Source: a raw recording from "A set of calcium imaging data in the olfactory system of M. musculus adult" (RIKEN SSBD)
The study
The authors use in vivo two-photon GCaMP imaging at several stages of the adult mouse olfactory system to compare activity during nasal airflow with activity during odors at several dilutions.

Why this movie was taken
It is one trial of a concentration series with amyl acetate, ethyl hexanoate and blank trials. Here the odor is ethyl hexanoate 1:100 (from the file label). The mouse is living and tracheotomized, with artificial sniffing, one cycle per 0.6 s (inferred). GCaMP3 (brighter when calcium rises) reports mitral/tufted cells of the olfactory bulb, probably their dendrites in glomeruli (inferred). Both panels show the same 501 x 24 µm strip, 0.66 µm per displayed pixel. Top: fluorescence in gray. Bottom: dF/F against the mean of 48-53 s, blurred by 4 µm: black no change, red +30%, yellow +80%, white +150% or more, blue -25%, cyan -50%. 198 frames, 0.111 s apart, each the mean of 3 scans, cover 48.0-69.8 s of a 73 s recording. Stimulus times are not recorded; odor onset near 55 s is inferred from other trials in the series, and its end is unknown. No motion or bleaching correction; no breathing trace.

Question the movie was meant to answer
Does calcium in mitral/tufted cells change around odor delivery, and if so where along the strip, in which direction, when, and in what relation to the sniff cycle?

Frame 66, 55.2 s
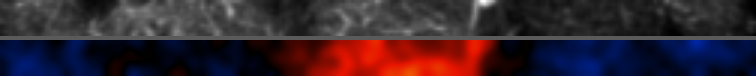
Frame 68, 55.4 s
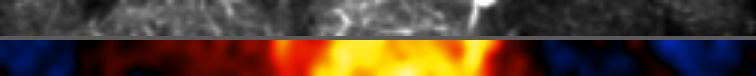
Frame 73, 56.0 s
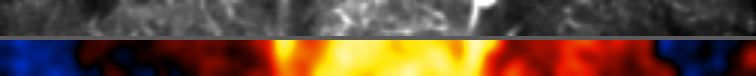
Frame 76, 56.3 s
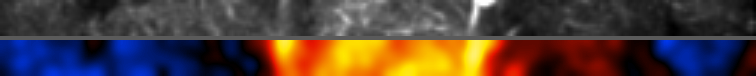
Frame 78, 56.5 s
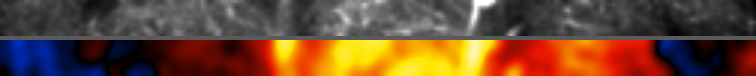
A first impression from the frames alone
Collapse, silence and late reactivation could be passage into and out of sensory depolarization block. The first zone reaches about +100%, collapses by about 58 s, loses even its airflow ripple, and reactivates from 65-66 s, when odor is probably clearing. The notes consider adaptation, inhibition and an offset response. Another mechanism fits all three phases: the most sensitive sensory neurons stop spiking under a strong odor through depolarization block and resume when concentration falls back into range. Such block is established for sensory neurons in other work; here it is inference. It predicts loss of airflow-driven activity during the silence and later reactivation after higher doses.

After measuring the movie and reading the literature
Odor silences one glomerulus, then it reactivates
In one mouse, one patch of olfactory bulb fires, falls quiet and fires again around a strong odor; a second odor gives a similar sequence whose restart time barely changes over a 27-fold dose range, so blocking of overdriven nose cells is not needed to explain the pattern, though it was never tested directly.

The decisive tests of the proposed mechanism could not be run: no lower ethyl hexanoate dose, no sensory-terminal recording and no odor trace was available. What follows is one zone in one mouse, one ethyl hexanoate trial, three amyl acetate trials and one blank.

Seen: ethyl hexanoate 1:100 drives the core of the middle zone through three phases. It rises at 55.2 s, peaks at 55.9 s, is half-decayed by 57.1 s, sits at its pre-odor level by 62-64 s, and is halfway back up at 66.4 s. Sniff-locked ripple falls from 4.7% to about 1%, then returns at 16%. None of 12 core strips has ripple above 3x noise in the silence. But the ripple was weak to begin with, and the blank passes that test in only 4 of 12 strips. The margins decay 2-3 s later, and an edge neurite keeps 13% ripple.

The first reader proposed sensory neurons entering and leaving depolarization block. That predicts lost airflow drive and later reactivation at higher dose. Amyl acetate offers an indirect test in the same zone. All 3 of 3 doses give a transient, trough and rebound; the blank gives none. Rebound half-crossing is 62.86, 62.65 and 62.75 s at 1:100, 1:900 and 1:2700, and 12 of 12 strips keep ripple in each trough. So a similar sequence arises while the zone is driven, with restart time nearly independent of dose. Ripple loss also occurs with falling drive, in zone 4 after odor.

Measurements on the other side: only ethyl hexanoate abolishes the core ripple. Its rebound trails zone 4's fall by 4.3 s, against 1.6-1.8 s. And early rebound in amyl acetate is slightly later at higher dose (20% crossing 62.05, 62.02, 61.95 s), although zone 4's fall has a similar order, as clearance would give. The edge neurite argues against complete loss of input only if it belongs to this glomerulus. It matches the core's phase within 7 degrees after amyl acetate, but differs by up to 59 degrees during odor, so that assignment is weak inference.

Averaging 3 scans cannot create seconds-long phases. It does limit timing claims below one sniff.

The best account, inferred, is adaptation or suppression followed by an offset rebound. Its site is untested. The nearest paper opened reports on/off responses in M/T output, 28 of 500 measurements, not seen in input (PMC8474650); suppression mirrored in glutamate is also reported (PMC8059884). Block remains possible for ethyl hexanoate, about 10%; a related sodium-channel mechanism is proposed in print (PMC6045664). The source paper was not available; the file name suggests its concentration-series figure uses this trial.

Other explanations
1) Sensory depolarization block in and out: about 10%. For: core ripple 0 of 12 strips in ethyl hexanoate, late rebound, small dose order; Na+ channel inactivation at high odor is proposed for mouse ORNs (PMC6045664). Against: 3 of 3 amyl acetate doses give a similar sequence with ripple kept and half-crossing within 0.21 s; edge neurite still driven. Caution: this is another odor, so it shows block is not needed, not that block is absent.
2) Sensory adaptation, or odor inhibition of sensory neurons, without block: about 35%. For: glutamate input can adapt strongly at higher concentration, and suppressive M/T signals nearly always have suppressed glutamate (PMC8059884). Against: ripple persists in the amyl acetate trough. Untested here.
3) Inhibition or adaptation in the bulb with rebound: about 37%. For: on/off and polarity-changing responses seen in bulb output, not input (PMC8474650); neighbors peak while the core is silent. Against: no input recorded. Untested here. Rivals 2 and 3 form the preferred explanation.
4) Phasic core and sustained rim as separate populations: about 13%, compatible with 2 and 3.
5) Motion, bleaching, averaging or display: under 5%.

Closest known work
Nearest: PMC8474650 (passages opened): two-photon M/T glomeruli; 28 of 500 measurements had both on and off responses, others changed polarity, not seen in input. Same: on/off output pattern. Left as new: only the loss of sniff-locked ripple in a core while its edge stays driven, n = 1 trial.
PMC8059884 (passages opened): glutamate and calcium in M/T dendrites; adapting, suppressive, concentration-dependent patterns, mostly matched in glutamate. Different: input measured; no late rebound in the passages read.
PMC3578271 (passages opened): OFF responses in juxtaglomerular neurons and 2% of 91 glomerular regions; latency follows odor duration. Different: not M/T dendrites, no transient-silence-rebound in the passages read.
PMC6045664 (passages opened): depolarization-induced Na+ inactivation proposed to limit ORN spikes at high odor. Different: Ano2 knockout; no silence and recovery in the passages read.
PMC11908152 (passages opened): M/T responses that rise then fall with concentration, modeled by inhibition. Different: dose axis, not time.
PMC6397952 (passages opened): M/T cells signaling concentration steps up or down. Different: spikes, sniff by sniff.
PMC4585128 (abstract only): habituation after 30 s odor from reduced peripheral input.

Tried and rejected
Bleaching or global focus change: rejected, zones move in opposite directions. Spill of zone 3's ripple into the edge neurite: unlikely, 159-degree phase difference. Motion or saturation as source of the neurite's ripple: unlikely, ripple in all three row bands, sniff-locked frame shift 0.065 px, at most 1% saturated. Averaging: each frame is the mean of 3 scans (0.111 s) and timing uses smoothing over about one sniff, so differences in timing well under a sniff (0.6 s) are not secure; averaging cannot make seconds-long phases, and it passes sniff-rate ripple elsewhere (zone 3, 41.5%). The excerpt ends at 69.8 s, so the full ethyl hexanoate rebound is not seen. F0 is not compared across movies because display contrast may be set per movie. No paper on block in mouse sensory neurons with silence and recovery was found.

